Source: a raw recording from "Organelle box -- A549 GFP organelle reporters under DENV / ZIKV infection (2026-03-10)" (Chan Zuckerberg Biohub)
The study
Live A549 human lung adenocarcinoma cells, each well carrying one GFP-tagged marker (NPM1, H2BC21, ACTB, SLC3A2 or G3BP1), were imaged in 3D every 6 h on a spinning-disk confocal, in two uninfected wells, a dengue-virus well and a Zika-virus well.

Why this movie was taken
It is one of 16 dengue fields (well C2) with the H2BC21 marker; the collection also has 16 Zika fields (D2) and 31 uninfected fields (A2, B2). Fields of one well may overlap and are not independent replicates. Nobody chose this field for what it shows. Left: GFP-H2BC21, marking chromatin, maximum projection that may not span the cells' whole depth, gamma 0.7, brightest parts can saturate. Right: label-free phase of the same field, one plane. No channel reports which cells are infected. Three frames, at 0, 6 and 12 h after the first; filming began a few hours after virus was added, exact time and dose not given. Cells can move, divide or detach unseen between frames. Later frames, with no cells in focus, were cut. 0.353 µm per pixel. No correction for bleaching, drift or focus.

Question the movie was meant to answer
Do chromatin, nuclear shape, cell shape or cell number change over 12 h in a dengue-exposed well, and if so how?

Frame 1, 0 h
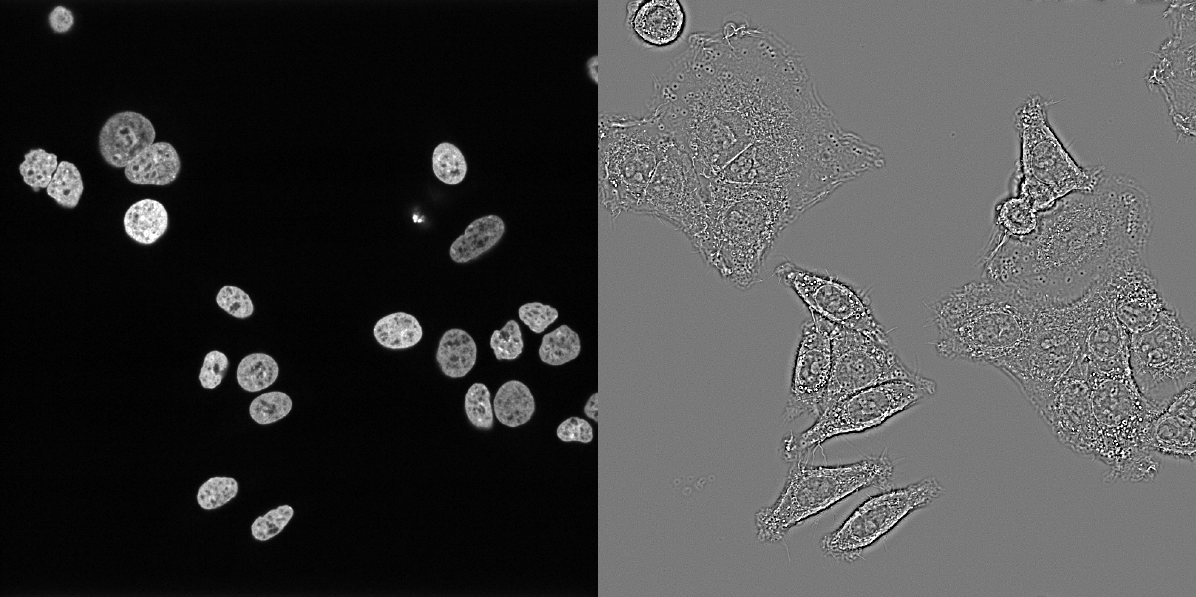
These A549 lung epithelial cells carry GFP on H2BC21, a core histone H2B, so the signal follows DNA packaging: open chromatin looks fine-grained, compacted heterochromatin brighter, and nucleoli appear as holes where chromatin is sparse. Phase contrast adds cell outline and adhesion. Dengue virus replicates on ER-derived membranes in the cytoplasm, so any nuclear effect would probably be indirect, through stress, cell-cycle change or death, although in human liver cells its capsid protein enters nuclei and binds core histones, H2B included [PMC3164731]. The experiment asks whether such effects appear over 12 h; nothing here says which cells are infected.

Most cells are in interphase and well attached. Roughly two dozen smooth, mostly oval nuclei have clear nucleolar holes, and the cells form flat islands or spindle shapes with thin protrusions. The population is already uneven: two large nuclei abut within a broadly spread region, perhaps one binucleate cell, and a few others are lobed, which is common in this aneuploid cancer line.

One small, rounded cell, about 12 µm across and joined to an attached neighbour, holds its chromatin in tiny, intense clumps, with a faint blurred patch of chromatin beside it in the neighbouring cell body. It could be a cell late in mitosis with only part of its chromosomes in the imaged depth, or a cell dying by apoptosis; one frame cannot tell. Another rounded cell keeps a small but intact nucleus, so it may be poorly attached or detaching.

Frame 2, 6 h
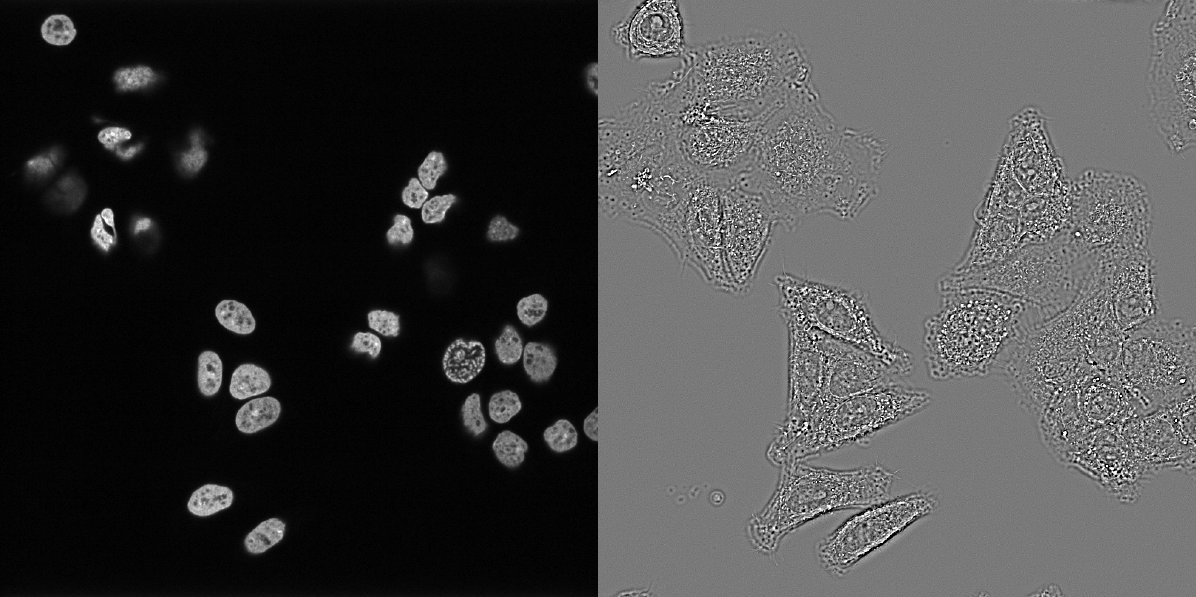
Several cells have probably divided since the last frame, so this population is still cycling despite virus exposure: visible nuclei rise from about 25 to 32. In the central-right island a lone oval nucleus is replaced by two smaller, irregular ones, most simply daughters re-forming after mitosis, though their cell looks compact and undivided in phase. Lower in the same island, a large round nucleus is likewise replaced by two of about 60% its area, which share its H2B signal almost equally. The broad, thin cell above it now holds two dim nuclei where there was one long, notched nucleus, either another division or two overlapping nuclei moving apart.

Four small nuclei now cluster where one intact nucleus lay beside the small rounded cell. Together they carry nearly twice that nucleus's H2B signal, which fits two ordinary divisions, the rounded cell having been mitotic, better than one multipolar division or apoptosis; migration remains possible. In a neighbour, chromatin has condensed into distinct threads within a round nuclear outline, which suggests prophase.

The upper-left island now holds seven nuclei instead of five. Its brightest nucleus has given way to two misshapen ones, one on each side of a new cell boundary, so that cell has probably divided. Faulty segregation is possible, but several nuclei are blurred, partly out of focus. Its cells remain attached, and most nuclei in the lower-left group are slightly larger, as expected in interphase growth. The other rounded cell has spread somewhat and its nucleus has enlarged by about half, arguing against detachment.

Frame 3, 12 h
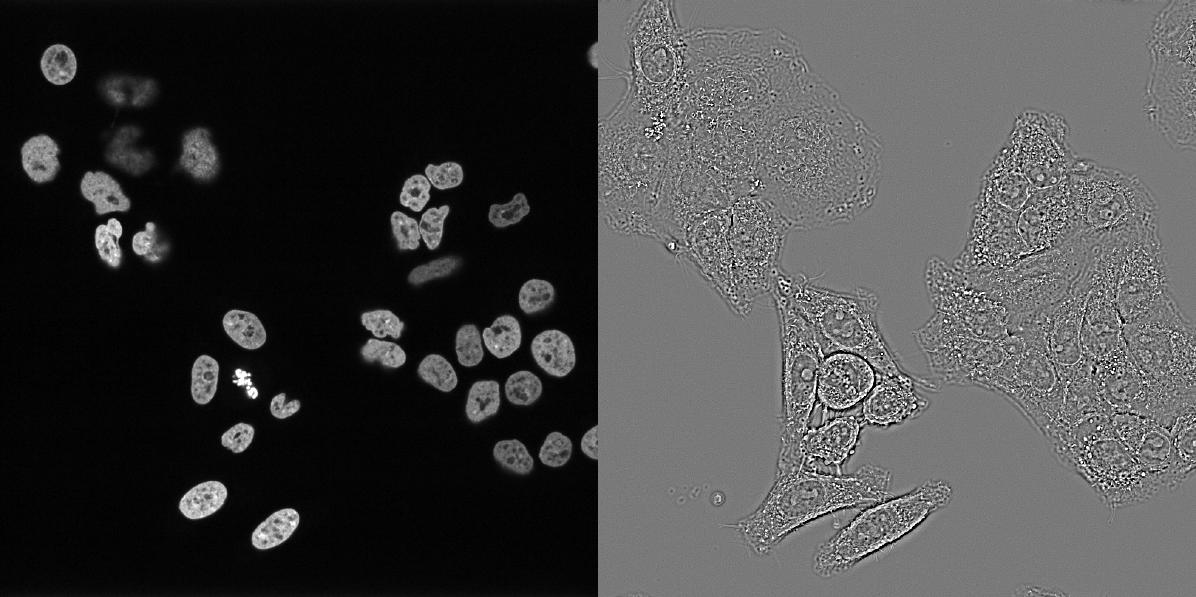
The population keeps cycling, with at least two probable divisions completed and another under way. The prophase cell has probably divided: its condensed nucleus is gone, the island has about one more nucleus, and two smooth interphase nuclei lie nearby in spread cells. In the lower-left group, two large adjacent nuclei have given way to a pair of small nuclei in compact cells, most simply new daughters, and one intensely condensed chromosome mass. That mass sits in a rounded cell about 20 µm across with a smooth, intact edge, favouring mitosis over apoptosis; its uneven clumps, one set apart at the end, could mean incomplete chromosome alignment.

The earlier two- and four-nucleus clusters persist and their nuclei have enlarged by roughly 15 to 50%, as in post-mitotic growth, though several stay irregular. The two undivided cells at the bottom of the field have larger nuclei, with about 1.4 and 1.8 times the H2B signal of 6 h, which could mean histone gain through S phase, although focus may contribute. In the upper-left island some nuclei look fuller, partly through better focus, while two others have dimmed and blurred out of the imaged depth. The daughters of its brightest cell remain lobed or fragmented, perhaps from faulty segregation.

The cells stay attached and spread, with no clear death. Over 12 h visible nuclei rise about 1.4-fold, from 25 to 34, within the range of three uninfected fields (about 1.3 to 1.6-fold), so this field shows proliferation rather than evident dengue damage, though infection status is unknown.

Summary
These A549 cells pass through the division cycle while mostly remaining attached. H2B-GFP follows their chromatin from loosely packed interphase, with dark nucleoli, through mitotic condensation to re-formed daughter nuclei. At 0 h about two dozen nuclei are visible, nearly all interphase. One small rounded cell holds compact chromatin. By 6 h four small nuclei occupy the area of that cell and its neighbour, with nearly twice the neighbour's H2B signal, so it was more probably mitotic than apoptotic. Also by 6 h, two nuclei in the right island have each been replaced by a pair, a thin spread cell above shows two nuclei in place of one, the upper-left island has gained two nuclei, several misshapen or blurred, and another cell's chromatin has condensed into prophase-like threads. By 12 h that cell has probably divided. In the lower-left group, one cell has apparently produced two compact daughters and its neighbour is rounded, with condensed chromosomes. Visible nuclei now number roughly 34. Meanwhile a rounded, isolated cell has spread, and several undivided nuclei have enlarged.

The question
The movie answers this partly. Chromatin, nuclear shape and cell shape all change, mainly as expected from division and interphase growth: threads at 6 h, a condensed mass in a rounded cell at 12 h, and small daughter nuclei at both times. Visible nuclei rise from about 25 to 32 to 34, or 1.4-fold, close to the 1.5-fold expected from the 21 h between divisions measured in uninfected A549 [PMC4964947]. Three uninfected fields of this collection rise about 1.3 to 1.6-fold over the same 12 h, and two other dengue fields 1.4 to 1.5-fold. Focus, migration and incomplete depth make these counts approximate. Indented or lobed outlines become somewhat commoner here but stay within the range of the uninfected fields, and the typical nuclear H2B level falls by 6 h in two of three uninfected fields as well, so neither points to dengue. I see no clear death or cell loss. A dengue effect is therefore not detected, but it is not excluded: infection status is unknown, few fields were compared, and in dengue-infected A549 a stress marker, phosphorylated eIF2α, was detected only from 24 h after infection [PMC2045667].

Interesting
1. The upper-left island's especially bright nucleus at 0 h may have been in G2; by 6 h two misshapen nuclei lie in its place, in cells separated by a new boundary, and they remain irregular at 12 h. Faulty segregation or poor nuclear reassembly is possible. Confidence is moderate for the shape, low for the cause, since focus varies and uninfected fields also hold lobed nuclei. Imaging every few minutes, with lamin and centromere markers and uninfected controls, would test it.

2. Two neighbouring lower-left cells entered mitosis within the same 6 h interval. They could be sisters sharing cycle timing, or coincide by chance. The timing is fairly secure, kinship unknown. Longer lineage tracking with a FUCCI cycle reporter would distinguish these.

3. The rounded cell at the upper-left edge spread while its nucleus's projected area roughly doubled, slightly more than half of the gain coming by 6 h and the rest by 12 h. Spreading may flatten the nucleus, the nucleus may grow after division, or the projection may first have caught only part of a taller nucleus. The enlargement is fairly certain, the mechanism not. Nuclear volume from full 3D stacks, with actomyosin inhibition, would separate flattening from growth.

